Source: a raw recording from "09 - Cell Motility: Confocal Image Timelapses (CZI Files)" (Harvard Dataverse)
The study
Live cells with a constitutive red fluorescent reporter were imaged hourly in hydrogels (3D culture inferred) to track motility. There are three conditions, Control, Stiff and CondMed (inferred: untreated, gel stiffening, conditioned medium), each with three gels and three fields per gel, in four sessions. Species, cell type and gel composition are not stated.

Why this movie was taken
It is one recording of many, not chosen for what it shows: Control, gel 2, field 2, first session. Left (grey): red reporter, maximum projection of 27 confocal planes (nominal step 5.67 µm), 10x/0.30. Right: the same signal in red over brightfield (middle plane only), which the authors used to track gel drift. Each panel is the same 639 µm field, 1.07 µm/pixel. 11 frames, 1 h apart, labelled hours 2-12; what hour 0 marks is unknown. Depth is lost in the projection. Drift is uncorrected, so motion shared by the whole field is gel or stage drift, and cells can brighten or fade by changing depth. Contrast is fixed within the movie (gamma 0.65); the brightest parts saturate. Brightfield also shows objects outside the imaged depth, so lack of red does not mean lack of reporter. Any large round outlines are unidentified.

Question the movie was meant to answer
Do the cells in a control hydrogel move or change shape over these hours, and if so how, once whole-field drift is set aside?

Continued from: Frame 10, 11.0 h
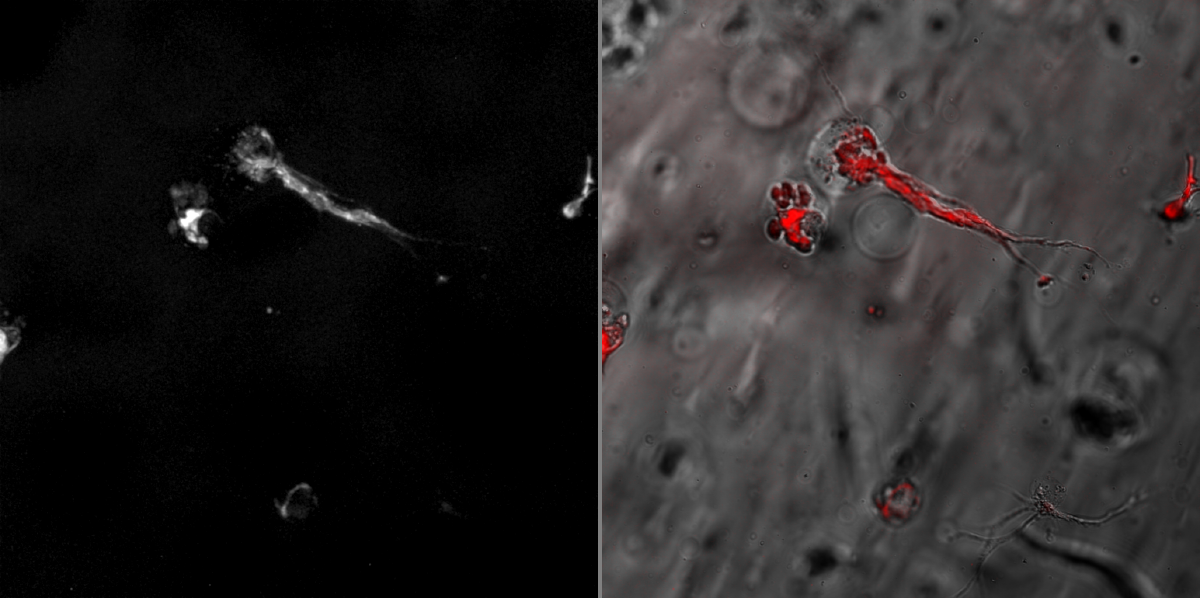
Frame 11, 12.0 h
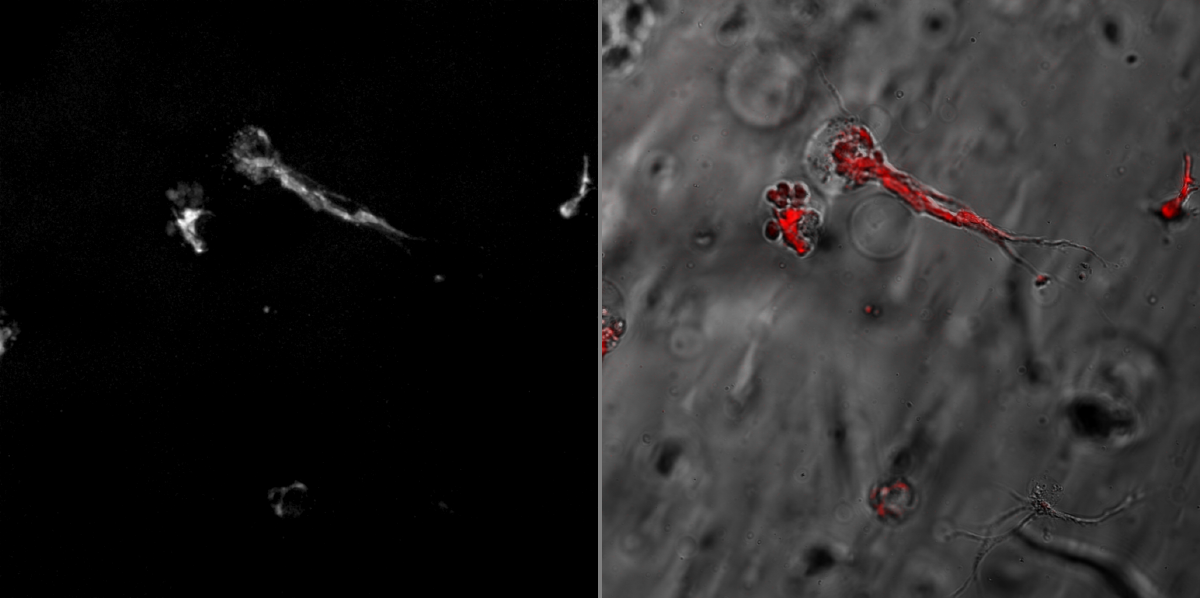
The compact neighbour swaps protrusions once more. Its lower arm lengthens by roughly 9-11 µm beyond a field drift of about 3 µm and becomes straight and bright to the tip. The curved process opposite shortens by about 7-10 µm, and the fine spike beside the core stays out and stands clearer. The cell is probably shifting actin growth and cytoplasm between competing sites, none anchored well enough to pull the core, which moves little more than 1 µm. Its dim lobes persist.

At the left edge, the cell's bright body withdraws or dims, its outer margin draws in about 3 µm beyond the drift, and its side spike disappears. Its looped rim becomes granular again, weakening last hour's case for reabsorbed blebs; contraction and fragmentation both remain possible. The dim body below keeps its thick arc of rim but folds its side process into a small loop, and stays put.

The long and branched cells hold. At the opposite edge, the process that advanced about 30 µm between 3 and 9 h stays extended, yet its body has moved no more than about 1 µm. Across these ten hours the cells remodel their edges, and one lengthens a process steadily, but none visibly migrates; whether adhesion, gel confinement or cell health limits them remains unknown.

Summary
To travel through a gel, a cell must extend a process, anchor it and pull its body after it. These cells show the first step, its reversal, or both, but not the last. The compact cell swings back and forth. Its lower arm brightens at 3 h, then shortens at 6 h, regrows at 7 h, splits at 8 h, contracts at 9 h, curls out at 10 h, shortens at 11 h and straightens out at 12 h. Its bright core rocks by up to about 4 µm, broadly with the arm, while its dim lobes stay nearly in place. Actin growth, cortical contraction and cytoplasmic flow probably drive this, but the reporter shows only where cytoplasm goes.

The long cell retracts at one end. Its reporter-filled tip retreats along its upper branch from 2 h, rounds into a bulge by 5-6 h, falls back about 13 µm by 7 h and then steadies. The thread ahead, present from the start, never changes course. A fine side filament appears only at 5 h.

The right-edge cell does the opposite: from 3 to 9 h it lengthens one process by about 30 µm, roughly 5 µm per hour, and holds it to 12 h, yet its body moves no more than about 1 µm. The dim body draws in at 9 h and rounds out by 10 h. The branched cell holds its main arms. The left-edge cell puts out and loses side spikes, and its visible bright part shrinks, partly because of drift.

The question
The movie answers partly. The cells change shape, but none visibly migrates in a sustained way. Relative to nearby outlines and debris, the compact cell's core makes no clear net journey, while its arm differs at 7, 10 and 12 h. The long cell's body is in place at 2 and 12 h; its filled tip retreats, most clearly between 5 and 7 h. The right-edge cell gives the clearest directed change, with its process short at 3 h and long at 9 h. Whole-field drift explains most shared displacement, including the 9 µm shift at 4 h. Few cells, hourly sampling, cropped edge cells, lost depth and uncertain viability limit the answer. One control field cannot show how typical this is or how stiffening or conditioned medium would alter it.

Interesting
1. The compact cell remodels its bright side while its dim lobes persist, apart from a brief distortion at 5 h. They could be stable blebs, as in some confined cells (PMC6158345), or fragments, or a second, dying cell touching a live one. The contrast is clear; its meaning is uncertain. Nuclear and membrane dyes, a caspase reporter and high-resolution z-stacks would distinguish these.

2. The long cell's thread outlasts its reporter filling without bending or recoiling. It looks like a retraction fibre, the membrane tether migrating cells leave at their rear (PMC11473597), although here the body has not moved away. I am confident of the withdrawal, less of the thread's identity. Membrane and actin labels, plus tracking of gel-bound beads, would show whether it is alive, attached and pulling.

3. The right-edge cell advances a process for six hours without its body following. It may be exploring an easier path, or its body or nucleus may be unable to pass. The advance is clear; the cause is a guess. A nuclear label, bead tracking and a longer recording would test it.

4. A small reporter-positive body stays at the end of the long cell's lower branch, with a faint reporter link toward the shaft at 7 h. It might be an anchored tip, a shed cytoplasmic fragment or a separate small cell. Confidence in its identity is low. Photobleaching it would test cytoplasmic continuity; a nuclear stain would test for a cell.

